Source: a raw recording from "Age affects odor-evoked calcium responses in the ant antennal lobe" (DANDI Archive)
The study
The authors image calcium in the antennal lobe of living clonal raider ants (Ooceraea biroi) given general odorants, alarm pheromones or paraffin oil solvent, asking whether odour coding differs between young, nurse-like ants (about two weeks) and older, forager-like ants (about two months).

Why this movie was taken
It is one of many recordings across ages, odours and two concentrations (3% and 48%), not chosen for what it shows. A 15-day-old worker is given 3% 4-methyl-3-heptanone, an alarm pheromone, triggered from 2.4 to 7.4 s. GCaMP6s (brighter when calcium rises) is in Orco-positive olfactory sensory axons in the glomeruli. Two-photon, right lobe; up is lateral, right anterior, though the picture may be rotated or mirrored. Top row: mean of 4 planes 25-70 µm deep; bottom: 4 planes 85-130 µm. Left: fluorescence, contrast set per row. Right: dF/F against the first 3 volumes (dark grey none, brighter a rise, black a fall). 40 volumes, 1.21 s apart, 0-47.18 s; pixel 0.385 µm. Only 8 of 33 planes are used, so glomeruli outside them are missed. Planes are aligned in x and y only; depth shifts can cause flicker or mottling, and bleaching slow dimming.

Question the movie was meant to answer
Does calcium in the sensory axons change around the odour, and if so where, when and for how long?

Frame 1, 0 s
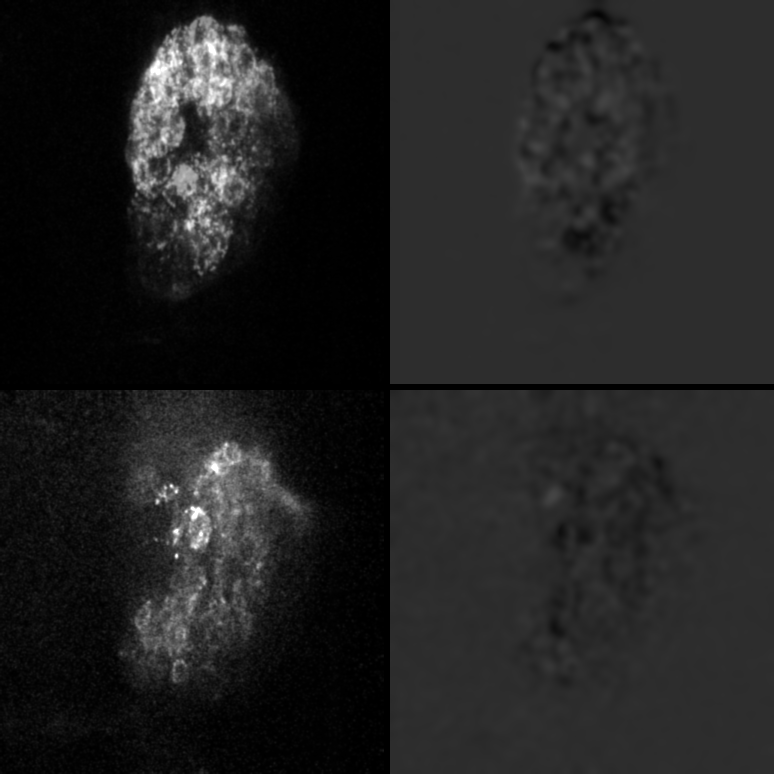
This is the right antennal lobe, the ant's first olfactory relay. Sensory neurons in the antenna pair an odorant receptor with the co-receptor Orco and send axons here, where axons carrying the same receptor are thought to converge on one glomerulus. Spikes reaching the terminals open calcium channels, and the calcium entry drives transmitter release onto projection neurons and local interneurons. GCaMP6s sits in the sensory axons, so it reports this input rather than the lobe's output. The alarm pheromone will test which glomeruli receive input; in other work on this species, alarm pheromones activated only a few.

The lobe is now at rest, 2.4 s before odour. Resting GCaMP6s shows the anatomy: the shallower planes hold tightly packed, axon-rich glomeruli around a poorly labelled gap, probably unlabelled neuropil or tract, with one compact, evenly filled glomerulus beside it. Deeper, several glomeruli appear as rings, suggesting that terminals concentrate at their rims, and a faint strand leaving the lobe's edge may be an axon bundle. Brightness also reflects expression and axon density, so it does not rank activity. The dF/F is only weakly mottled, with no glomerulus-shaped rise; this volume belongs to its own baseline, and its small dark patches are probably depth shifts.

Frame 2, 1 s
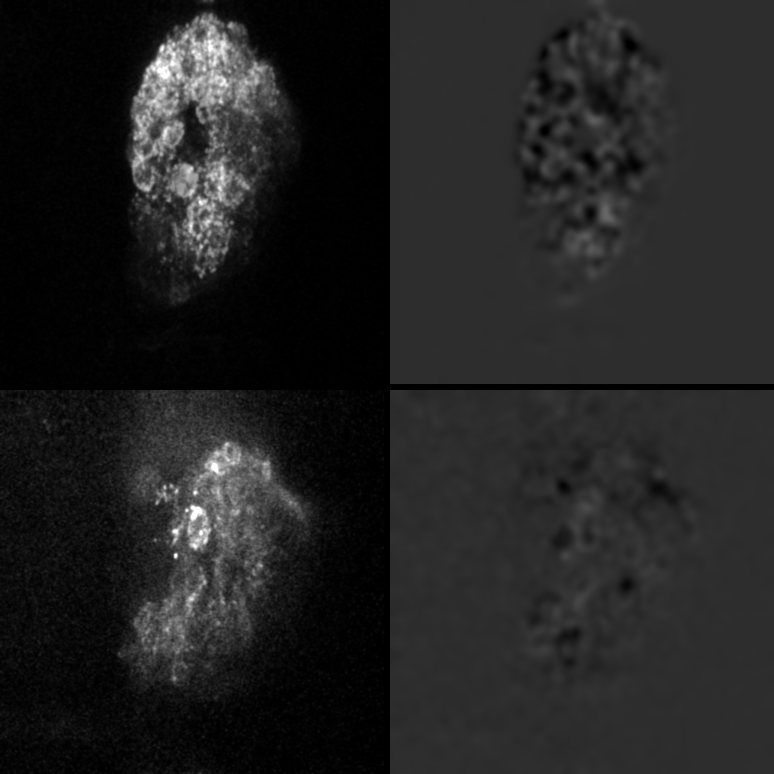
The sensory axons are still waiting for the odour, about 1.2 s away, and no glomerulus shows a convincing calcium rise. What changed is probably the tissue's position: the living brain seems to have moved slightly in depth, perhaps pushed by muscle or haemolymph movement. In the shallower planes, glomeruli beside the unlabelled gap now have sharper rims, and dF/F breaks into fine, neighbouring rises and falls. Input to a glomerulus should instead raise calcium across the terminals of one receptor type together. The group of glomeruli at the lobe's tapered end, partly below baseline before, is now modestly above it. Spontaneous firing could contribute, but the opposite shift across much of the rest of the lobe favours movement.

The sharper rims show that shallow glomeruli, too, can hold their labelled terminals near the edge, so this arrangement is not confined to the deeper planes. Those deeper glomeruli show only weak, scattered changes. A real odour response will have to exceed this flicker and last.

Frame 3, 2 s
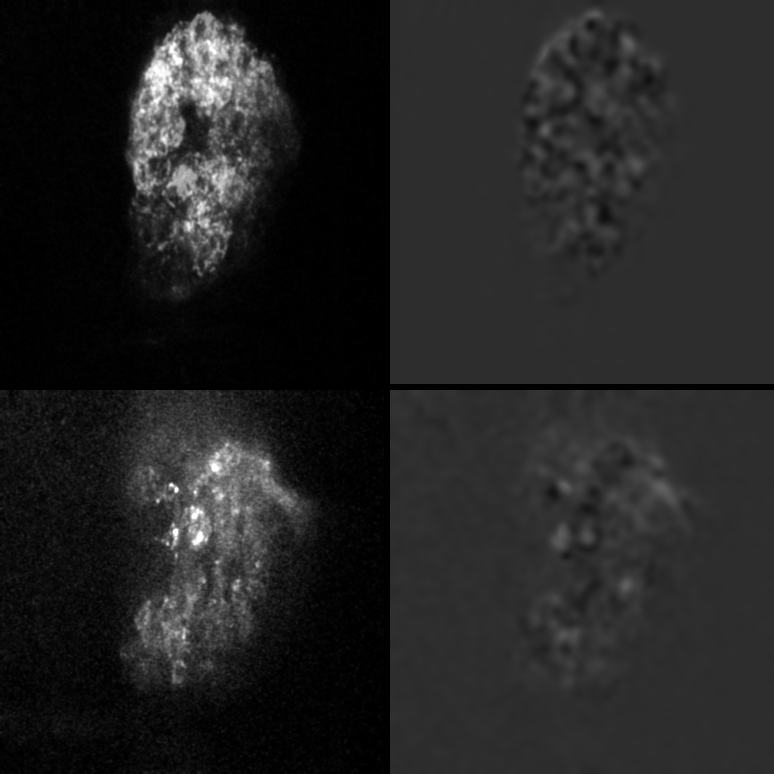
The sensory axons still show no odour response: the valve is only now being triggered, and the vapour must reach the antenna before receptors can open and spikes travel to the lobe. The brief rise in the glomeruli at the lobe's tapered end has broken into small rises and falls, which weakens the case for spontaneous firing there and supports movement in depth.

The anatomy fits this. Shallow glomeruli that had crisp rims now look more filled and confluent, and the clearest deep ring has become separate clumps, as if a different slice through the same terminals were being imaged. The presumed axon bundle at the deep edge has gone from below to slightly above baseline, probably because more of it lies in these planes; a calcium rise in its axons is possible but unproven.

This volume completes the three-volume baseline, so such reversals are partly built in. From the next volume, a rise has to be judged against this unsteady rest.

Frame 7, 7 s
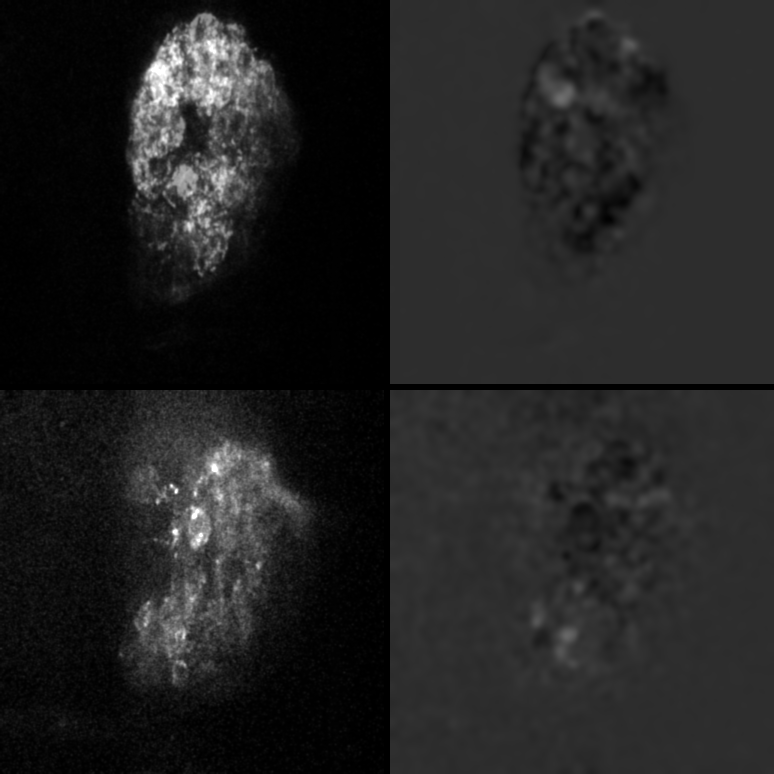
The alarm pheromone is probably now driving a small subset of sensory axons. In the shallow planes, a compact, two-part patch between the unlabelled gap and the lobe's edge, toward the blunt end, is already more than 20% above baseline at its brighter spot by 5 s and holds near 25% to 7 s. It rises as a unit, as expected if terminals sharing a receptor fire together and calcium enters them. The site reached only 10% at rest, so part of the rise may be movement, but not obviously all. A weaker deep rise near the tapered end, partly ring-like at 6 s, reaches about 20% at 6-7 s, against 12% at rest. The first clear rise comes about 2.4 s after the trigger, which leaves room for vapour delivery, weak drive at 3% and slow GCaMP6s.

In another young worker given this pheromone at 48%, patches at closely matching places in both depths rose at the same time, which favours odour input at both. A small shallow rise on the lobe's opposite shoulder was already present at the trigger and does not grow, so it is probably movement.

Much of the remaining shallow lobe sits below baseline, especially its tapered end. Because the clearest deep ring has re-formed and the presumed axon bundle loses most of its rise by 7 s, movement in depth probably explains much of this; inhibition of terminals by local interneurons is possible but unproven.

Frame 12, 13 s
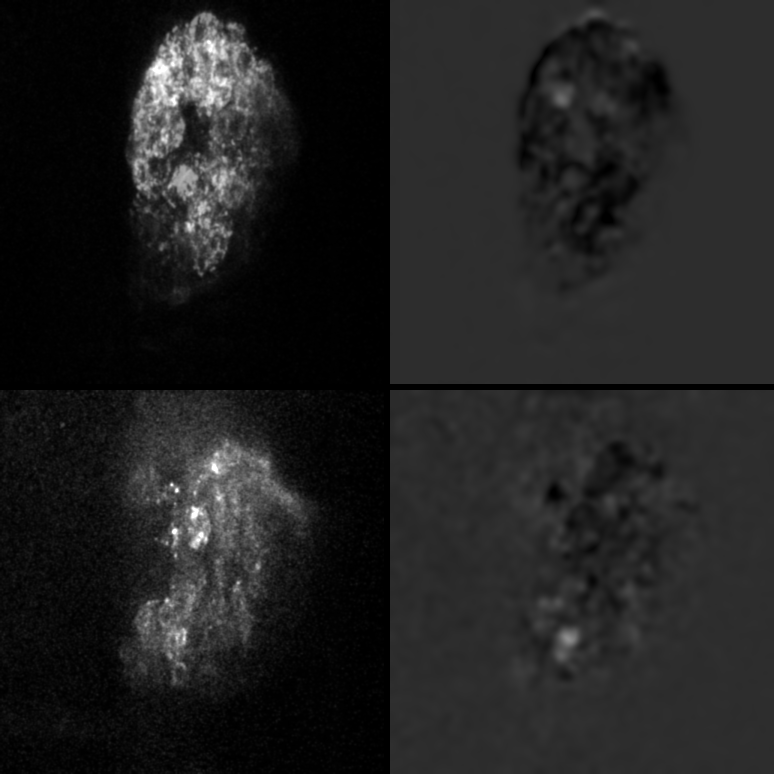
The deep sensory input, near the tapered end, now becomes the strongest and most convincing one. It rises just after the valve closes at 7.4 s, from about 20% above baseline at 7 s to over 30% at 8 s and nearly 50% through 10-12 s, then drops to about 30% at 13 s. It forms a curved, glomerulus-sized patch roughly 9 µm across. Up to 12 s the same rim of terminals brightens almost without changing its pattern, as expected if calcium fills axons already in view rather than a new slice arriving. GCaMP6s decay alone would probably not hold it near its peak for several seconds, so these axons may still be firing, perhaps to lingering pheromone. In another young worker given this pheromone at 48%, a rim-labelled glomerulus at nearly the same place about doubled its signal and also stayed high well after the valve closed. A smaller fall right beside the patch is a caution, since movement may add to the rise.

The shallow two-part patch does not fade steadily after odour: its brighter spot stays at 22-26% through 12 s. At 13 s the upper part disappears in one step, leaving one spot at 16%, just as the lobe's rim darkens and the deep ring breaks into clumps. The terminal pattern within the deep patch changes in the same volume, so the tissue has probably shifted and the latest dimming at both depths is partly movement.

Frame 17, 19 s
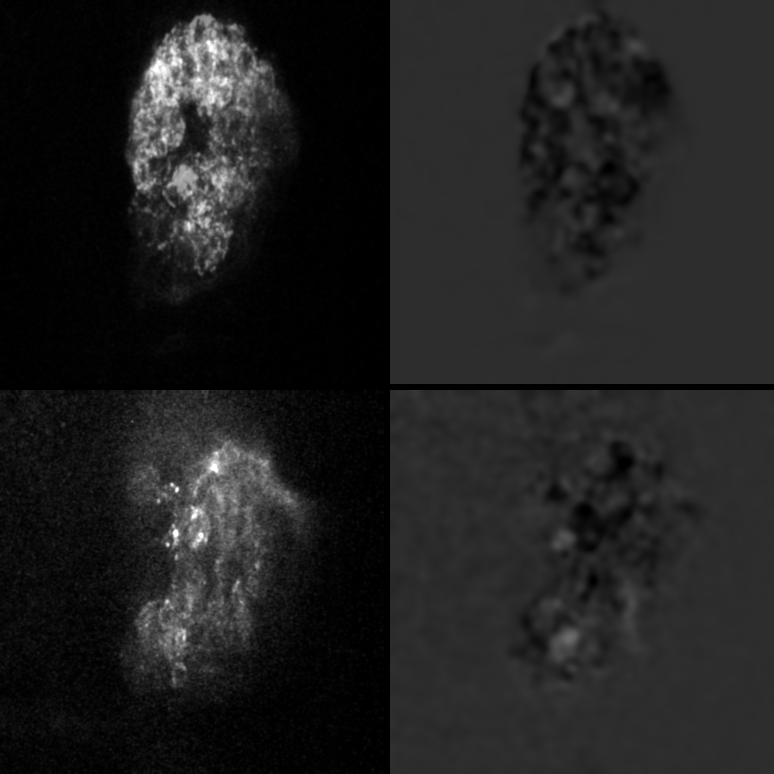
The shallow input has probably almost ended, while the deep one near the tapered end persists about 12 s after the valve closed. That glomerulus-sized patch does not decay smoothly: it dips to about 20% at 15 s, recovers to nearly 40% as a curved patch at 17-18 s, then softens to about 20% at 19 s. Lingering pheromone, slow receptor shut-off or slow calcium clearance could keep it raised, since GCaMP6s decay alone should be faster. In fruit flies, calcium in some sensory axons also outlasts the odour (PMC5960692). In the ant given 48%, the matching glomerulus was still strongly raised at this time, so a real lasting signal is plausible here too.

Movement probably shapes the dip and recovery. The rim's terminal pattern inside the patch, disturbed at 15 s, is again close to its earlier form at 17-18 s. In the same volumes, terminals beside the deep ring and the presumed axon bundle brighten while the ring's upper rim stays dark; these rises weaken by 19 s. This looks more like tissue shifting in depth than new glomeruli joining. The shallow spot sharpens again at 17 s as the lobe's rim darkens, as at 13 s, so part of its contrast also comes from the slice. By 19 s only a faint ring remains.

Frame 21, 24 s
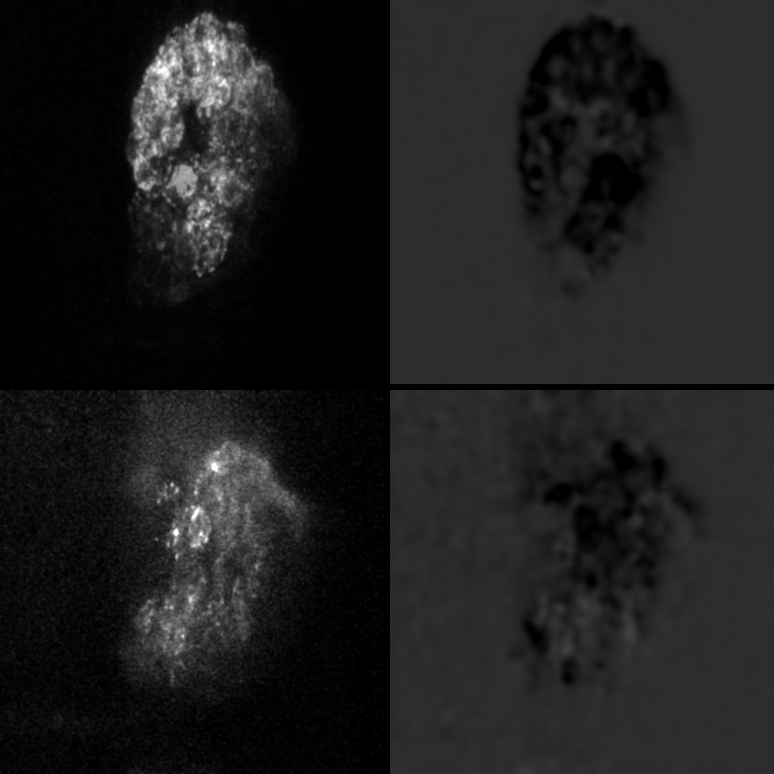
The deep sensory input near the tapered end probably wanes here, though movement hides its course. Its glomerulus-sized rise is still clear at 21 s, about 13 s after the valve closed, then weakens at 22-23 s, as expected if the pheromone clears, receptors shut off and terminals pump calcium out. At 24 s it collapses into faint streaks, but the labelled terminals there also change from a clustered glomerulus to scattered strands, so this last step is probably a different slice of tissue and does not time the end of firing.

Both depths dim together at 24 s, to almost 20% below rest in the shallow planes and about 15% in the deep ones. The loss is spread fairly evenly from blunt to tapered end and arrives mostly within one volume. Bleaching is too slow for this, and lobe-wide inhibition of terminals is possible, but the compact, evenly filled glomerulus barely changes while its patchier neighbours darken, which favours movement in depth. The terminals beside the deep ring brighten at 21 s and fade by 24 s, next to a persistent fall, so they remain a poor candidate. The faint shallow ring outlasts 19 s, but is essentially lost by 24 s.

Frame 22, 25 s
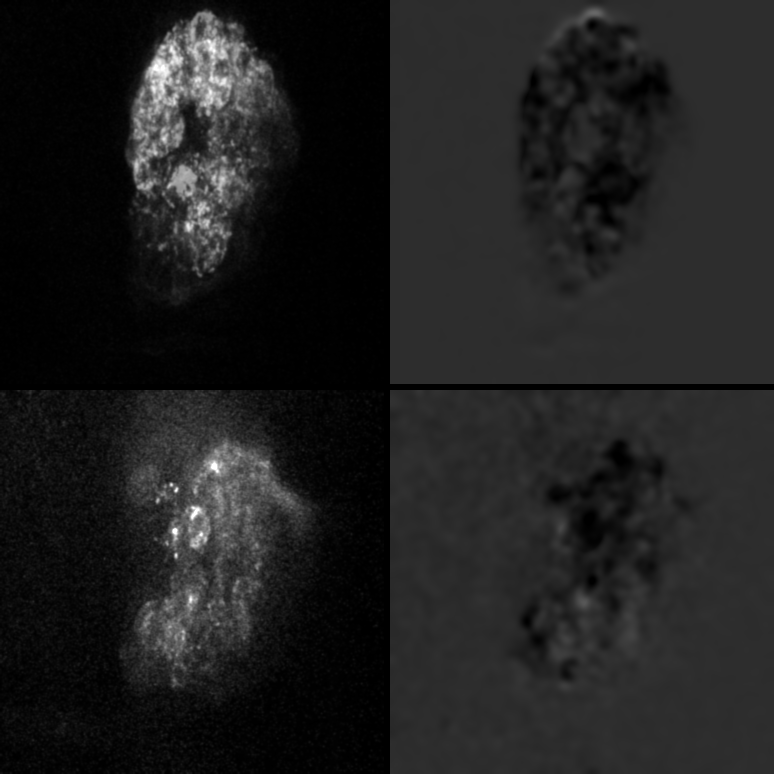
The deep sensory input near the tapered end is nearly lost from view, but whether the axons have stopped firing is uncertain. The terminals there regroup from scattered strands into soft, rimmed glomeruli, so the tissue seems to have moved partly back, yet the broad rise seen at 21 s does not return: the site is only about 4% above baseline. Much of the lobe again lies close to its earlier slice, which would suit a real waning. But the terminals inside this glomerulus still do not show the rim pattern they had during the response, so its own slice may differ. One compact spot and some diffuse brightening remain, beside the same persistent fall. The spot is smaller than the earlier glomerulus-sized rise and new in this volume, so renewed firing of a whole receptor type is unlikely.

The presumed axon bundle returns almost to baseline and the fall across the shallow lobe eases, while a thin crescent at the blunt edge rises above baseline. Opposite changes like these fit movement better than lobe-wide inhibition letting go of the terminals. The shallow two-part input does not reappear.

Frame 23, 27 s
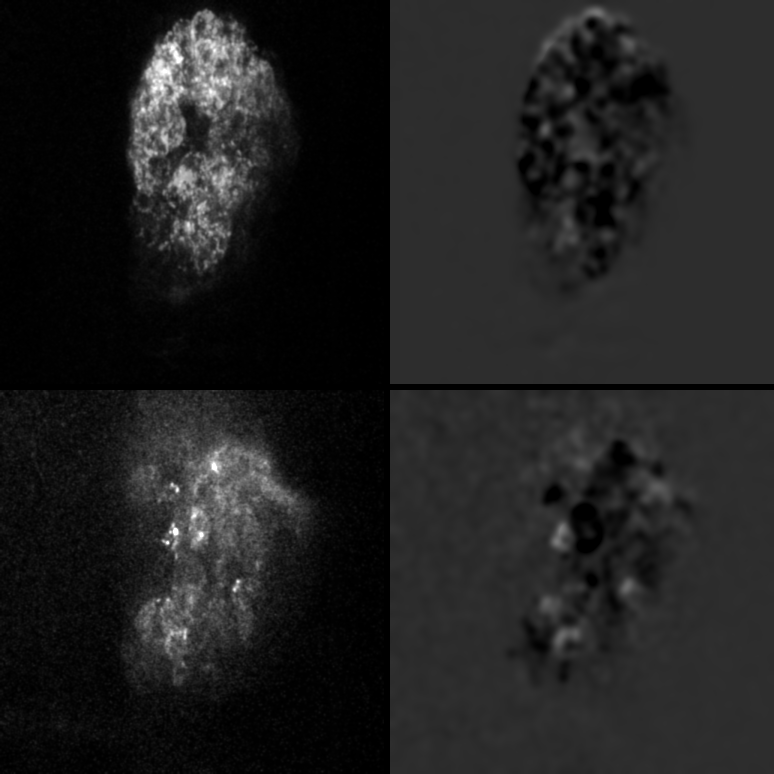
The sensory axons show no new odour-like response here; the tissue has most likely shifted in depth again, about 19 s after the valve closed. The deep ring sinks to a sharp dark outline while the terminals beside it brighten and the presumed axon bundle rises, much the same combination as at 17-18 s. Fresh clusters of terminals also come into view on the opposite side of the deep lobe, with a matching rise.

A small curved rise, about 15% above baseline, reappears near the tapered end where terminals now form a crisp partial rim, and the compact spot from 25 s is gone. The rim resembles the one that brightened during the response, so the responding glomerulus has probably come back into these planes and may still hold some calcium. Because the rise returns with the slice, it does not show renewed firing.

In the shallow planes, the compact glomerulus blends into its neighbours amid fine rises and falls. A faint spot, under 10% above baseline, returns at the brighter part of the earlier two-part patch, beside new deep falls, and the upper part stays at baseline, so this too is more likely slice than input.

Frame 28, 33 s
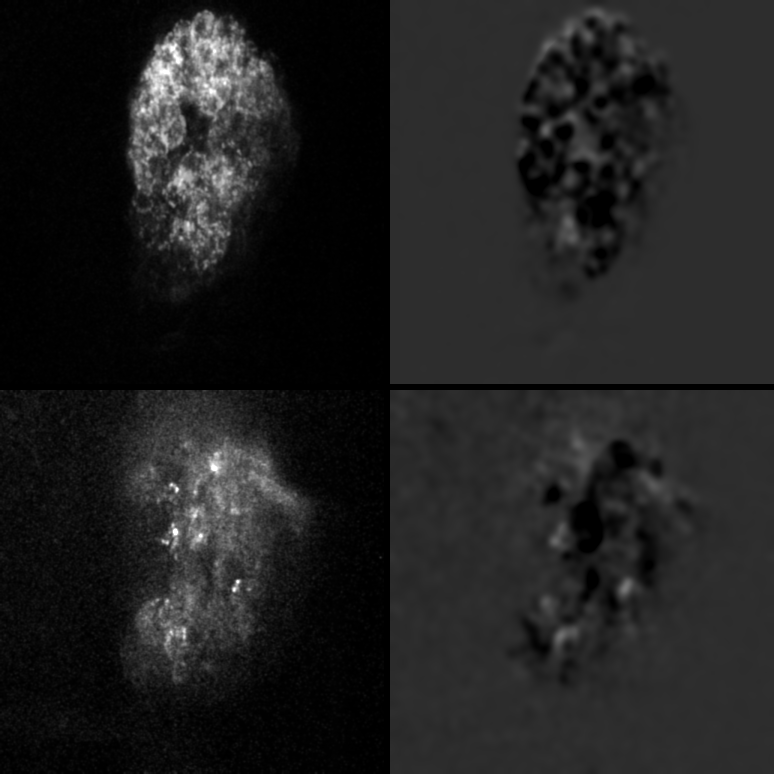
The sensory axons show no new odour response, and the lobe seems to have settled into a depth offset from its baseline, about 25 s after the valve closed. The deep rises near the tapered end, beside the ring and on the opposite side of the lobe all weaken by 30 s and partly recover by 31-33 s. Axons with different receptors need not fire in step without odour, so this shared dip favours movement. The curved patch near the tapered end peaks at 28 s, at about half its 10-12 s height, and is about 15% above baseline by 33 s. Its rim of terminals resembles the one that responded, so residual calcium, clearing slowly, is plausible, but the shared swings prevent a firm reading.

The deep ring's fall fills in to a nearly solid patch, probably because its labelled rim has moved further out of these planes. In the shallow lobe, glomeruli beside the unlabelled gap regain crisper rims, while round falls sharpen around them from 31 s. Such small, separate falls fit poorly labelled glomerular cores entering the slice better than lobe-wide inhibition. The weak spot at the shallow two-part site stays below 10% and declines, and a small shallow rise appears near the tapered end beside a strong fall, as a change of slice would produce.

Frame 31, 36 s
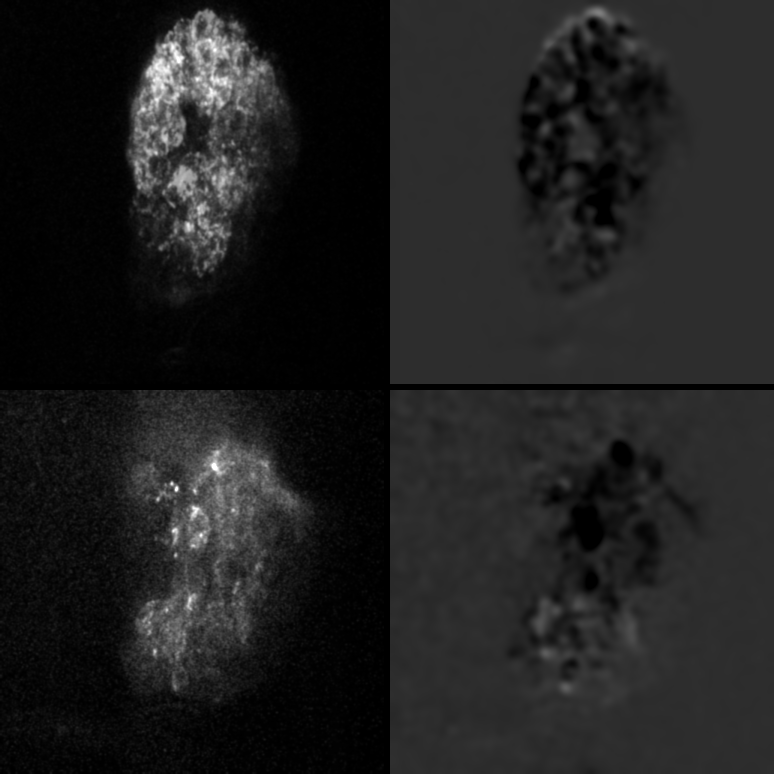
The sensory axons still show no new odour response almost 29 s after the valve closed; the lobe has probably moved out of the offset it held from 27 to 33 s. The curved rise near the deep tapered end holds at about 15% through 34 s and is gone as a unit by 35 s, replaced by weak, scattered brightening across several glomeruli, which does not look like input from one receptor type. So abrupt a loss, with the glomerulus's rim changing pattern in the same volume, fits a change of slice better than calcium clearance. The rises beside the deep ring and on the opposite side fade along with their terminal clusters, and the presumed axon bundle goes from above to below baseline. Several of these features, with the shallow crescent at the blunt edge, resemble 25 s, so the tissue may be alternating between similar depths.

A small ring of terminals re-forms within the persistent deep fall yet stays far below baseline, so its rim has probably returned only partly; lower resting calcium is possible. In the shallow lobe, round falls soften and the compact glomerulus stands out again, without the two-part input.

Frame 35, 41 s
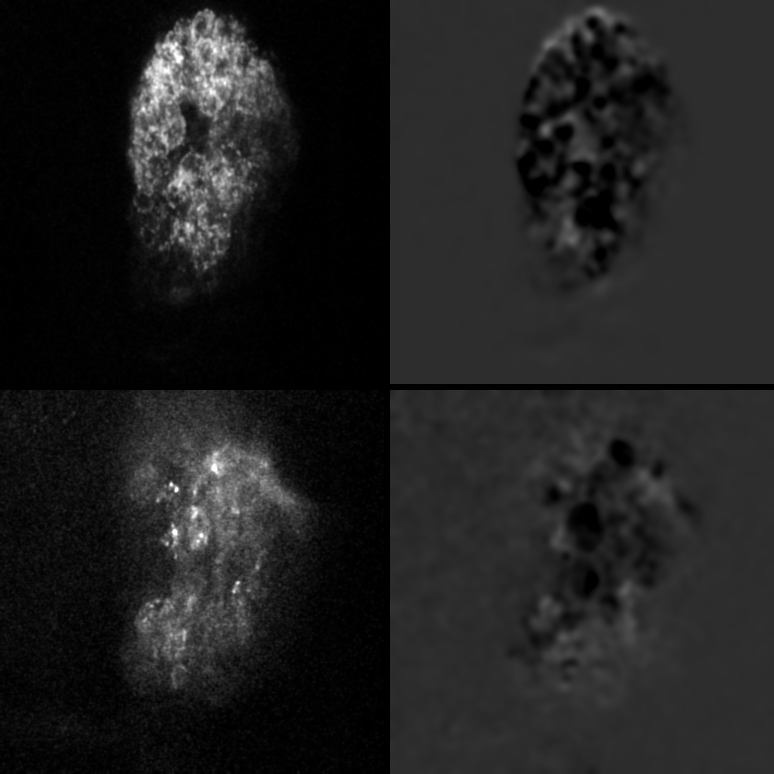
The sensory axons still show no clear odour response about 34 s after the valve closed; movement in depth probably drives most of this change. The fall over the deep ring is partly hollow at 39 and 41 s but nearly solid at 40 s, while the inner part of the presumed axon bundle rises, weakens and rises again in step. Such alternation between volumes suits tissue shifting back and forth, not axons with slow GCaMP6s signals.

By 41 s the lobe partly resembles 31-33 s: shallow rims beside the unlabelled gap are crisper, round falls have sharpened and terminals beside the deep ring have brightened. The curved rise near the deep tapered end has not returned with them, only diffuse brightening. Residual calcium there may therefore have cleared since 33 s, but the slice is not identical, so this is weak evidence.

A thin deep strand stays above baseline, and the small shallow rise near the tapered end, weaker at 34-36 s, recovers beside a strong fall. Neither looks like a whole glomerulus receiving input, and the shallow two-part input remains absent.

